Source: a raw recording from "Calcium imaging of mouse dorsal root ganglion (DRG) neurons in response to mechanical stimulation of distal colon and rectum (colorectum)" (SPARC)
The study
The authors removed mouse colorectum with its spinal nerves and dorsal root ganglia (DRGs, T12 to S1) still connected, kept them in 32–34°C Krebs solution, and recorded sensory neurons during mechanical and chemical stimulation of the colorectum, to characterize colorectal afferents and locate them among the ganglia.

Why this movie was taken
It is one of many recordings, not chosen for its content. It shows the L6 DRG of mouse 20201009 (saline group; sex and age not given) during graded colorectal distension (steps from 15 to 60 mmHg, read from the file name). "Lyr1" probably means one focal layer. VGLUT2 sensory neurons express GCaMP6f (brighter when calcium rises); only a small share of a ganglion's neurons serve the colon. Widefield. Left: fluorescence, reduced in size. Right: same field, aligned, each spot's rise over baseline relative to its surroundings (black none, white 8%), lightly smoothed in space and time. It hides field-wide changes; focus shifts, movement or debris can light it up, and rings or crescents are probably dust. One frame in 7 of 1225 was kept (175), so brief events can be missed. Stimulus onset, frame times and scale are unknown; complete recordings in this series last about 30–35 s.

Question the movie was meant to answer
Do any neurons in this ganglion change their calcium signal during colorectal distension, and if so, which and when?

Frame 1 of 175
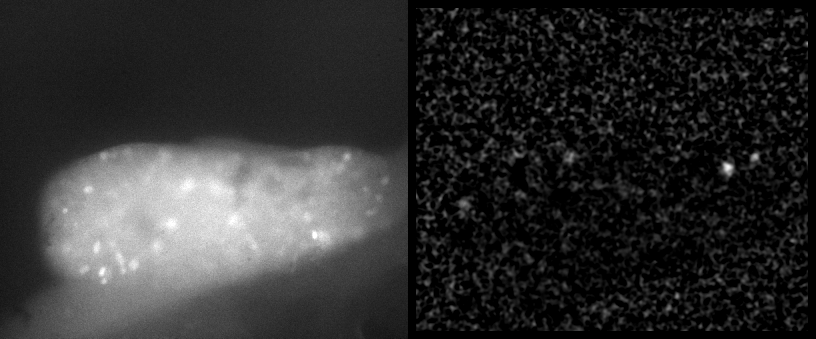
This is an L6 dorsal root ganglion, a cluster of sensory cell bodies whose axons run out to the colorectum and other pelvic and hindlimb targets and in to the spinal cord. When distension stretches the gut wall, mechanically gated channels in colonic endings depolarize the terminal. If spikes follow, they travel along the axon and can invade the soma, where voltage-gated calcium channels open and GCaMP6f brightens. Firing is therefore read out far from the stimulus, and slowly, because the indicator decays over hundreds of milliseconds or more. Graded pressure could separate low-threshold afferents from those recruited only at noxious levels, though few cells here should serve the colon.

The ganglion now looks mostly quiet. Small bright somata stand out against a diffuse glow, probably out-of-focus neurons and axons, but resting brightness also reflects expression, depth and cell health, so it does not prove firing. Two compact spots near one end of the ganglion already sit above baseline, one matching a small bright cell at its edge; fainter patches elsewhere barely exceed the noise. The two could be spontaneously active neurons, or calcium still falling from earlier firing, but a slight focus difference could do the same. With onset unknown, I cannot tie them to distension yet.

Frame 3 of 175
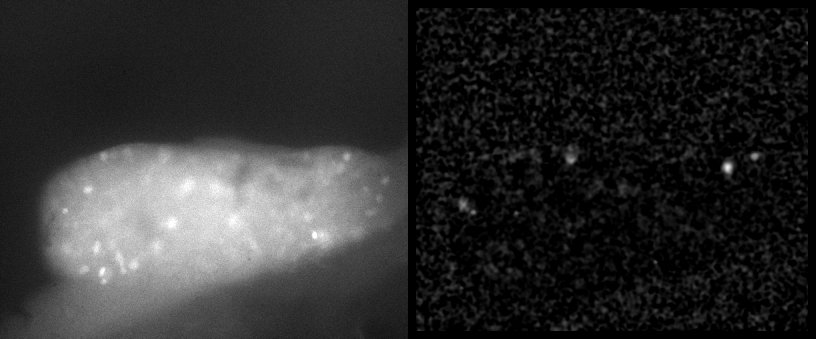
The ganglion shows no new response. A few neurons simply hold a raised calcium signal over what is probably about 0.4 s, if the recording is complete. The two spots near one end persist in place, so they are not noise. The edge spot matches a small bright soma, while the stronger one lies where the raw image shows no distinct bright cell, as a dim or deeper neuron might.

Two of the patches I called barely above noise now look real: one on a faint soma along the upper margin, the other at the far end beside a small bright cell. They probably emerge because the background flicker fell, perhaps as time smoothing took in more frames, rather than because these cells began firing.

Steady elevation without a sharp rise fits ongoing low-rate firing or slow calcium clearance, but faster bleaching than in surrounding tissue or a focus offset could also start cells above baseline. Nothing here marks distension onset.

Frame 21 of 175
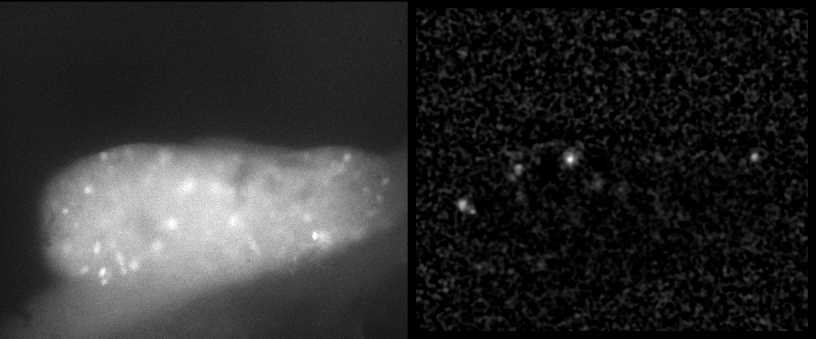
Over what is probably about 3 s, one neuron's calcium falls back to baseline, then the ganglion shifts and another neuron begins to respond. The strongest early spot, the one without a distinct resting soma, weakens quickly and is lost in the noise within about 1.5 s. Its bright neighbour at the ganglion edge persists, which argues against a shared focus shift. This decay fits calcium being pumped out and buffered after a burst that probably began before or near the start of the recording, so my "steady elevation" was wrong for this cell.

The faint soma on the upper margin holds its signal with some flicker and is now at its brightest. Just before the end, the whole ganglion moves by about a fifth of a soma's width and its overall fluorescence dips by 1–2%, so focus probably changed slightly too. One sampled frame later, a new compact spot appears between this soma and the persistent far-end pair, possibly a dim or deep neuron starting to respond. It still needs confirmation.

A pressure step could tug the attached nerve and recruit an afferent together, but bath movement beside a chance burst would look the same, and one onset cannot decide.

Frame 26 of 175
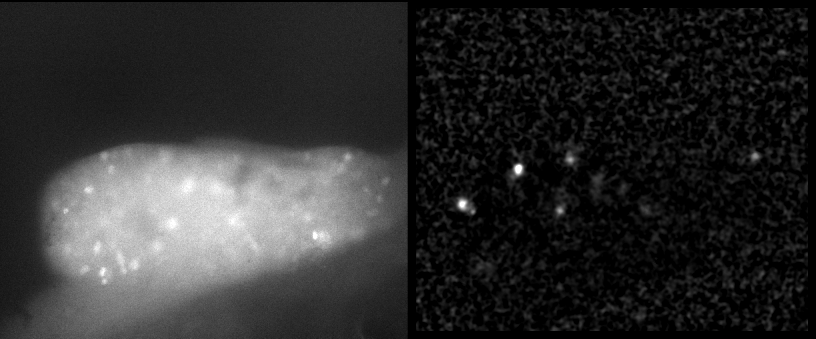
Several neurons now raise calcium within about 1 s (if the recording is complete), so the tentative new spot is confirmed as a response. That neuron climbs steeply over the first 0.4 s and stays near the top of the display scale, which hides any further rise. A small soma now stands out there in the raw image where it was barely visible, supporting a real calcium rise, probably from a spike train opening somatic calcium channels.

A second, weaker spot deeper in the ganglion rises almost together with it, peaks and begins to fade. The brighter member of the far-end pair climbs over the same period but more slowly, while its companion changes little.

The upper-margin neuron declines steadily and the edge cell dims slightly, so a shared focus shift is unlikely. The rises follow the small ganglion shift by only one to three sampled frames, and the ganglion stays displaced while they develop. If that shift marks a pressure step pulling on the nerve, these neurons could be early-recruited colonic afferents. One such coincidence is still weak evidence, and chance overlap of spontaneous firing remains possible.

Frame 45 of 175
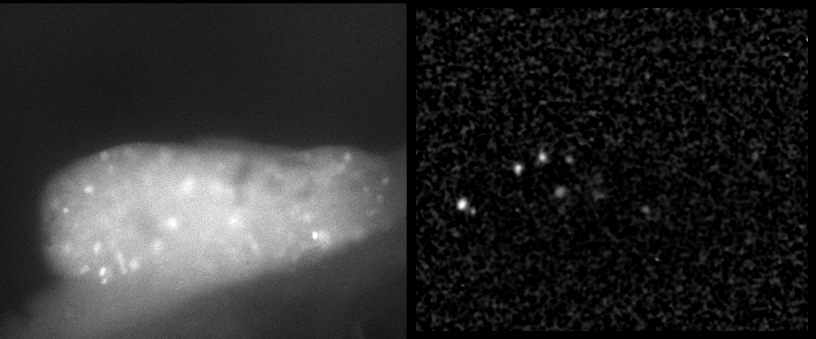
Three neurons in the far half of the ganglion raise calcium almost together within the last half second or so, just as the ganglion shifts further. The neuron that dominated earlier stayed high briefly, then fell near baseline in roughly a second, as calcium would when spiking stops and pumps clear it. It did so while the ganglion kept its displaced position, so movement did not switch it off. It has now risen again. A new compact spot appears between it and the upper-margin neuron, and a dimmer, broader one, perhaps an out-of-focus soma, rises deeper in the ganglion for a second time after a smaller response.

The brighter far-end neuron stays high throughout, suggesting sustained firing, while the edge cell slowly dims but remains visible.

All three rises begin within one or two sampled frames of the new shift, which leaves the ganglion nearly twice as far from its starting position. Most bright resting somata stay dark in the map, arguing against a pure motion artefact. A second, larger shift with near-synchronous onsets fits a higher pressure step tugging the nerve and recruiting afferents, although movement from another source would also coincide.

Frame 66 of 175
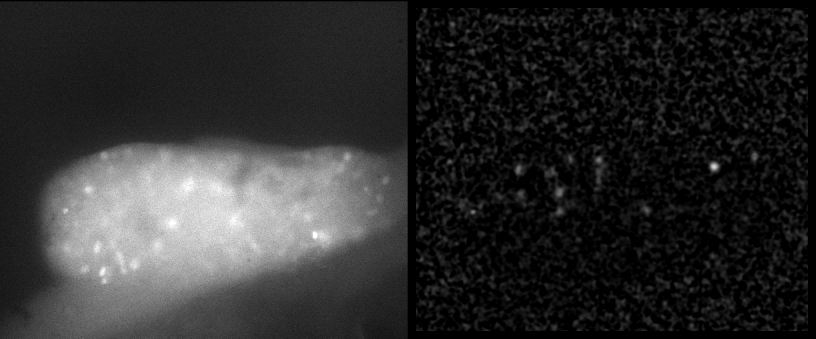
The neurons that rose together now separate, each following its own time course over what is probably about 4 s. The newly active cell near the upper margin peaks first and fades. The far-end neuron holds its calcium for over 2 s more, then falls to near baseline within about 1.5 s, while its weak companion persists. Their once-dominant neighbour dips, surges again and drops abruptly in the last two or three sampled frames, as the ganglion moves most of the way back to its starting position. The dimmer, deeper soma stays raised, so that earlier rise was real.

Toward the opposite end, a neuron brightens gradually and stays high as the others fall. It lies beside the edge cell but about a soma's width from the cell that decayed early on, while the edge cell itself has not moved. It is therefore probably a different neuron.

These opposing changes argue against a focus shift. The return of the ganglion could mark release of a pressure step, and the once-dominant neuron's drop fits that. The far-end cell quit earlier, which would mean adaptation under maintained stretch, though independent bursting could also produce such staggered endings.

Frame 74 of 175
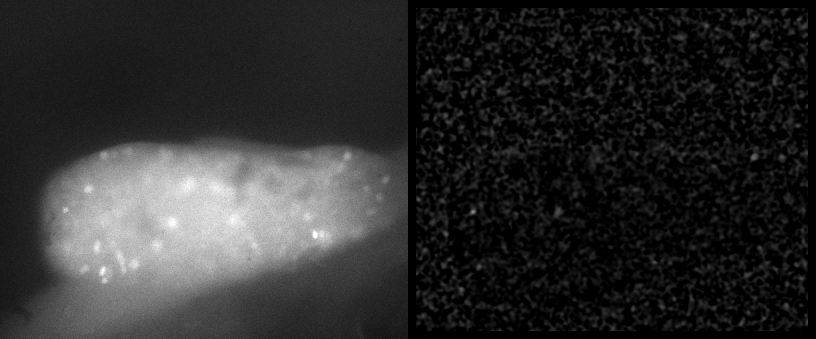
The ganglion falls almost quiet as most raised calcium signals return to baseline over probably 1.5 s, while the tissue completes its move back to its starting position. The strongly active neuron beside the upper edge cell declines steadily through most of this, as expected once spiking stops and calcium is cleared. Several mid-ganglion patches vanish much faster and nearly together, around the last small step of that movement. Fast decay after a shared burst could do that, but so could the position change, so I trust those patches less as firing neurons.

Toward the far end, one neuron stays raised after the mid-ganglion patches go. A separate small neuron, on the inner side of the weak far-end companion, brightens briefly, and both drop out within about 0.4 s. The brighter outer neuron of that pair simply finishes its decay. The weak companion and the upper edge cell hold through all this, so their small offsets may be tonic firing or a baseline difference.

A faint mid-ganglion spot reappears only at the end and is unconfirmed. Silence together with a return to the resting position fits release of pressure better than a chance gap between bursts, although pressure itself is not recorded.

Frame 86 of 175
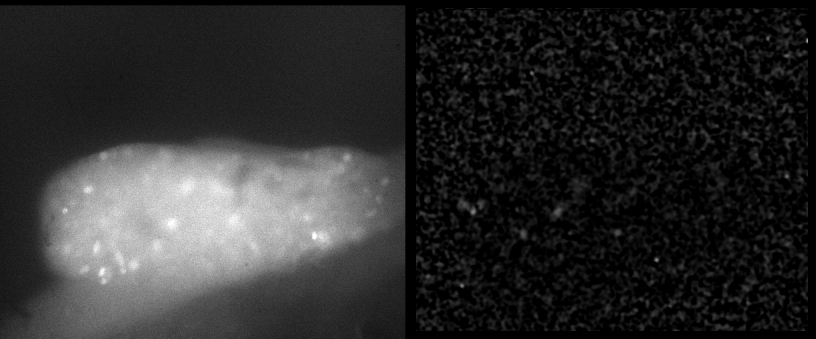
The ganglion stays nearly silent for probably about 2 s, then shifts again over the last two sampled frames just as several patches light up. Through the lull the edge cell and the weak far-end companion both keep small raised signals despite some flicker, fitting tonic firing or a baseline offset.

The unconfirmed mid-ganglion spot vanished, then returned one or two sampled frames before the shift began and persists now. Movement therefore cannot fully explain its return, and a dim neuron starting to fire is possible.

The other patches, including one at the far end where a neuron was strongly active earlier, coincide with the displacement and need to persist to count. Sharp points also appear outside the ganglion, where there are no neurons, so misaligned dust or fixed camera marks contribute. The displacement is about half a soma's width, already larger than the earlier two, and follows a lull in which the ganglion sat at rest. A higher pressure step pulling on the attached nerve could both move the ganglion and recruit afferents, but bath or stage movement would look the same.

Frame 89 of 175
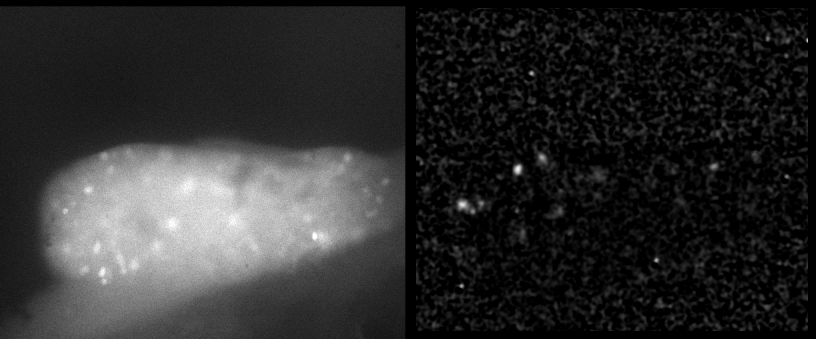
The same far-half neurons that rose together before now raise their calcium again, within probably about 0.6 s, as the ganglion settles into its displaced position. The outer far-end neuron leads, climbing first and then holding. A smaller neuron on the inner side of the pair rises more weakly, while the dim companion between them does not change. The once-dominant neuron, dark at first, follows one or two sampled frames later and is still climbing, together with its neighbour toward the upper margin. The cell beside the upper edge cell also rises, but faintly. Steep rises without decay suggest fresh spike trains reaching these somata, where calcium entry still outpaces clearance.

Repeated co-activation of this set, each time within a second or so of a ganglion shift, strengthens the case for a shared drive such as a pressure step recruiting afferents with different thresholds or delays. Colonic origin remains a guess.

The mid-ganglion spot that may be starting to fire holds its weak signal, while another patch disappears, so the displacement probably produced that one. Points outside the ganglion strengthen too, so misalignment persists, but it does not readily explain these delayed, cell-sized rises.

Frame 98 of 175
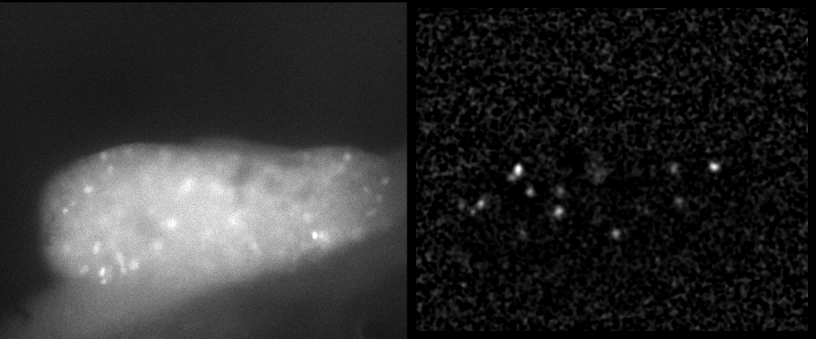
Activity spreads to more neurons while the first responders separate, over probably about 1.7 s. The outer far-end neuron that led stays high briefly, then falls almost to baseline within about a second, as expected when firing slows and calcium is cleared. It does so while the ganglion keeps its displaced position, so movement does not explain the fall. The inner far-end neuron strengthens and outlasts it. The once-dominant neuron stays near the display ceiling, while its neighbour toward the upper margin fades.

Deeper in the ganglion, one soma climbs steadily, a small one responds for the first time and persists, and another builds late nearer the middle. The cell beside the upper edge cell also rises strongly, confirming its faint start, while a separate neuron farther toward mid-ganglion peaks and weakens.

In the latest frame the ganglion moves most of the way back and the points outside it fade, yet these cells stay bright, so misalignment cannot explain the responses. Staggered onsets with brief and sustained responses would fit afferents differing in threshold and adaptation during a distension step, with the shift as its likely but indirect sign.

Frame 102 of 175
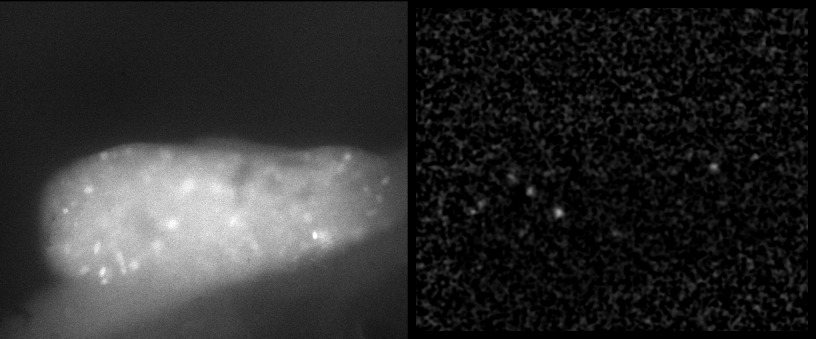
Several neurons stop or slow their firing almost together, over probably about 0.7 s after the ganglion moved back, while two deeper somata keep their calcium raised. The once-dominant neuron falls first and fastest, from near the display ceiling to almost baseline, within the range of GCaMP6f decay once spiking ceases. A dimmer spot touching it outlasts it by a few sampled frames, so this is probably a separate neuron whose signal was partly masked. The late-building mid-ganglion cell fades soon after it appeared, and the inner far-end neuron weakens too. The cell beside the upper edge cell dims but remains visible, while the edge cell itself is faintly visible again.

The small soma that joined early and the deeper one barely change, which argues against simple defocus. The ganglion itself hardly moves during this decline, so displacement cannot account for the falling signals. Near-synchronous decline straight after the tissue relaxes fits loss of a shared drive, such as pressure release, with the two holdouts adapting or clearing calcium more slowly. Burst endings that happen to coincide remain possible, but less likely.

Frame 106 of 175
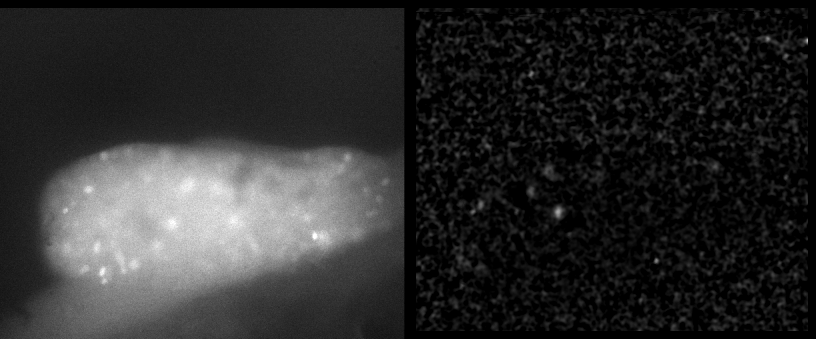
The decline completes in most cells, leaving one deeper neuron with a strong calcium signal that changes little over probably 0.7 s. Continued spiking would explain that plateau better than passive clearance, though slow calcium removal remains possible. The small soma nearby, the other holdout, now dims gradually, so they no longer behave as a pair. The cell beside the upper edge cell drops towards baseline within a few sampled frames, the edge cell fades too, and the dimmer spot touching the once-dominant neuron is lost more gradually.

In the current frame the ganglion jumps again, farther than at any earlier shift. The inner far-end neuron reappears after being almost dark, while the weak companion beside it stayed visible, and a diffuse patch appears above the small soma. Points outside the ganglion light up as well, so misalignment contributes and neither rise counts yet. Still, far-half neurons rose around every earlier shift, and each shift has been larger than the last. A renewed and stronger pull on the gut and nerve, perhaps a higher pressure step, is therefore worth testing against what these cells do next.

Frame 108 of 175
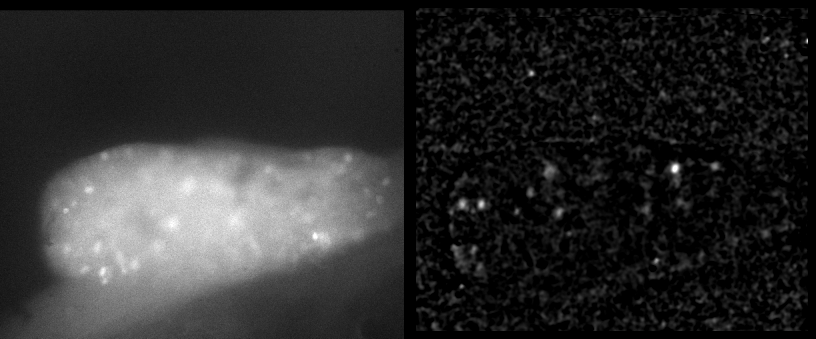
Two groups of neurons at opposite ends of the ganglion now raise their calcium, while the deeper holdout finally declines, all within probably about 0.4 s. The fastest riser is not the cell beside the upper edge cell but a neuron several soma widths nearer mid-ganglion, which responded more weakly during the previous shift. It goes from barely detectable to the display ceiling in two sampled frames. A small soma also emerges there in the raw image, supporting a strong new spike train that drives calcium in faster than it can be cleared. The cell beside the upper edge cell brightens only modestly, and the edge cell itself is lost in the noise. The outer and inner far-end neurons both climb, so the reappearance I left open now counts as a probable response.

The deeper neuron fades gradually, as expected if its prolonged firing is ending. The diffuse patch persists without sharpening into a soma. The ganglion's outline and points outside it still show misalignment, but this cannot readily explain the steep, cell-sized rises. The ganglion is now displaced by about a soma's width, the most so far. Co-activation at this fourth and largest shift favours a shared drive such as the highest pressure step, though pressure itself is not recorded.

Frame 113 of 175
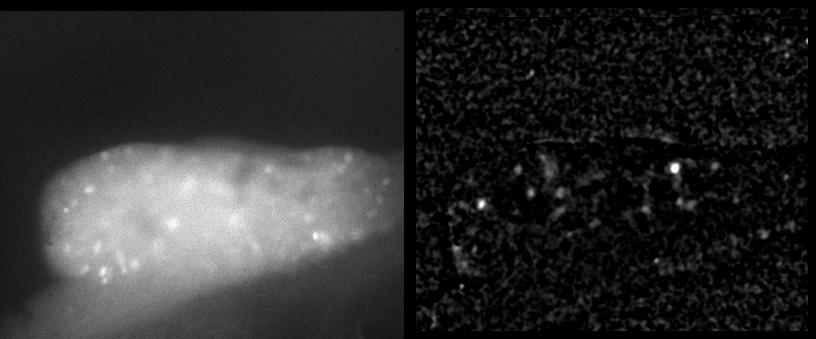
The ganglion's activity during this largest displacement now sorts into sustained and brief responders over probably 0.9 s. The neuron that jumped to the display ceiling, between mid-ganglion and the edge cell, stays there throughout, most simply from continued spiking, though the ceiling hides whether its calcium is still climbing. The far-end pair separates: the inner neuron strengthens and holds, while the outer one fades to a faint smudge, so its firing probably stopped or slowed early. This differing behaviour between close neighbours is hard to attribute to defocus.

The deeper holdout keeps fading, while the broad deep soma right next to it rises again. Both are visible together midway, which favours two neurons over one being displaced. A compact spot also emerges gradually at the once-dominant neuron's position, so that cell is responding again, later and more slowly than at the earlier shifts.

The diffuse patch stretches into a crescent because the neuron near the upper margin, active at the previous two shifts, brightens beside it. The crescent is therefore better read as two overlapping somata than as one structure. The point outside the ganglion dims, but edge misalignment remains, so weak new patches stay provisional.

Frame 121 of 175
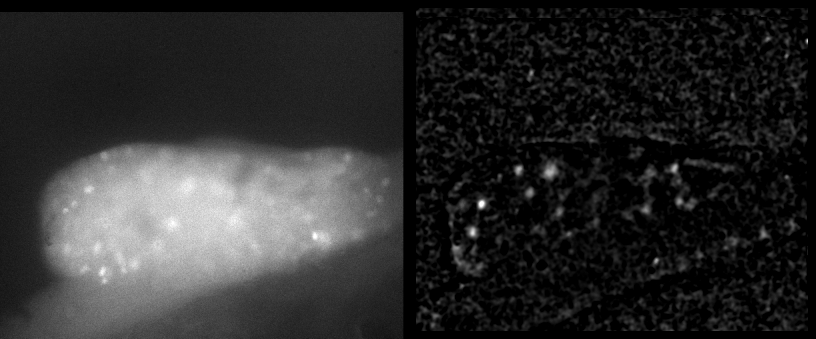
The active set turns over. The bright neuron between mid-ganglion and the edge cell slows its firing while other neurons toward the far end are recruited, over probably about 1.5 s. It stays near the display ceiling at first, then loses nearly half its signal over about three sampled frames and levels off, a pace compatible with partial calcium clearance as spiking slows rather than stops.

The once-dominant neuron dips briefly, then strengthens and holds, so its delayed response is confirmed. A second neuron appears near the far end, barely visible midway and clearly bright now, having shown nothing at the earlier shifts. The neighbouring inner neuron keeps its high calcium throughout, while the outer one flares again for under a second.

The diffuse patch contracts into a rounder, brighter spot as its upper neighbour fades, which fits a deep, blurred soma. Slow drift could still contribute, because the ganglion's outline also shows in the map. The ganglion stays displaced without an abrupt shift, so these opposite, staggered changes fit afferents that differ in threshold and adaptation under maintained distension. The second far-end neuron, active only now, could be a higher-threshold cell, but independent bursting fits too.

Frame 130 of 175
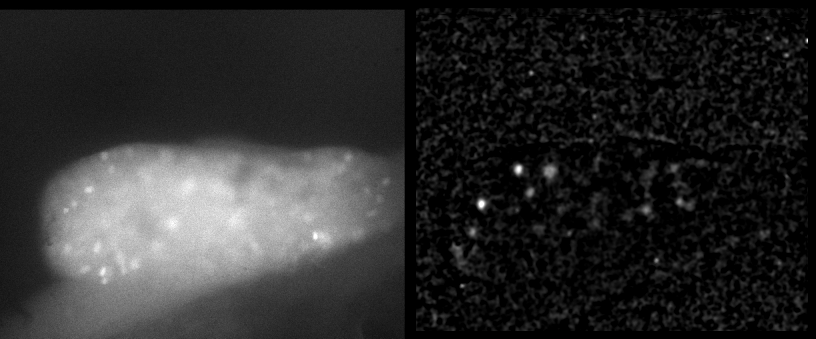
The ganglion's neurons keep redistributing their activity over probably 1.7 s. The inner far-end neuron holds its calcium near the display ceiling throughout, most simply through continued spiking. The second far-end neuron, just recruited, peaks after a couple of sampled frames and has dropped to a little over half, as expected when firing slows and calcium is cleared. The once-dominant neuron does the opposite, staying moderate and then climbing clearly near the end, probably as its firing intensifies.

The neuron between mid-ganglion and the edge cell rebounds, then fades again, so its earlier fall was not the end of its activity. The neuron that was strongest when recording began, near the edge cell, also brightens briefly and fades. The broad patch keeps its place and rounded shape, peaking midway and then dimming by about a third, which supports a deep, blurred soma.

The ganglion begins to move back in the current frame and its outline weakens in the map, yet the strong spots persist. Misalignment therefore did not create them. Opposite trends in close neighbours still fit either differing adaptation to a held stimulus or independent bursting.

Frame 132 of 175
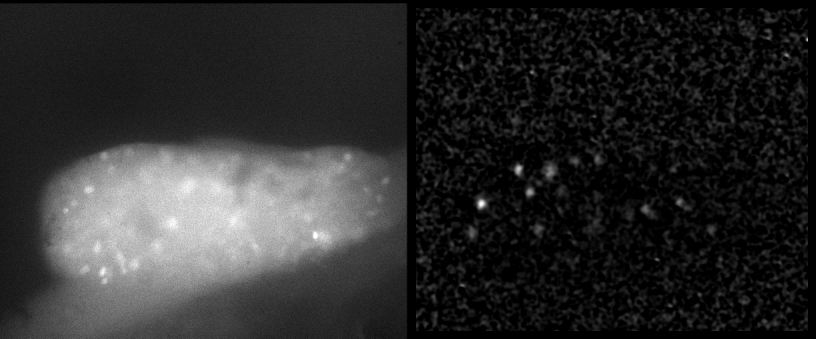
The ganglion swings most of the way back to its resting position, and several neurons begin to lose calcium as it does. The once-dominant neuron dims in both sampled steps, over probably about 0.4 s, as expected if its spiking slows and calcium is cleared. The inner far-end neuron softens only slightly and remains the strongest, so it is either still spiking or only beginning to clear. The second far-end neuron fades further, completing its burst, and the broad, probably deep soma weakens by about a fifth.

The smaller soma below it holds its signal, so a general loss of focus is unlikely to explain the other cells' fall. Two faint spots appear along the upper side of mid-ganglion only in the latest frame and may be neurons starting to fire, but need to persist.

The ganglion's outline has gone from the map while these somata remain, supporting real calcium signals. The return resembles the two earlier ones, which were also followed by fading activity. It is a plausible sign of a common off-switch such as pressure release, with each neuron stopping or clearing at its own rate.

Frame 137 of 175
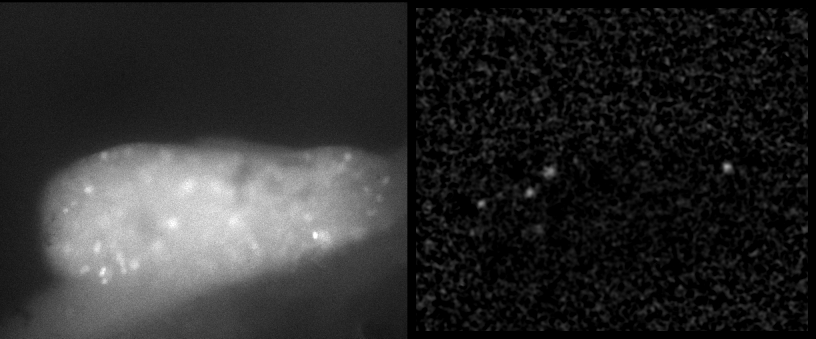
Most of the active neurons are losing calcium over probably 0.9 s now that the ganglion has moved back, while one at the opposite end fires anew. The inner far-end neuron falls steadily from near the display ceiling to a faint spot, so its slight softening earlier was the start of a real decline, as spiking slows and calcium is cleared. The once-dominant neuron is lost within two or three sampled frames.

Against this trend, the neuron near the edge cell that was strongest when recording began goes from undetectable to bright in one sampled frame and is brighter still in the next, consistent with a new spike train. The ganglion moves only slightly and smoothly here, so movement is an unlikely cause.

The small soma barely changes, and the broad patch dips then recovers, suggesting renewed activity in a deep neuron. The two faint mid-ganglion spots persist briefly but fade without growing, along with other weak patches, so they remain doubtful. The broad decline fits clearance after a shared drive ended. The lone onset, with no new shift, fits independent firing or a delayed response to release.

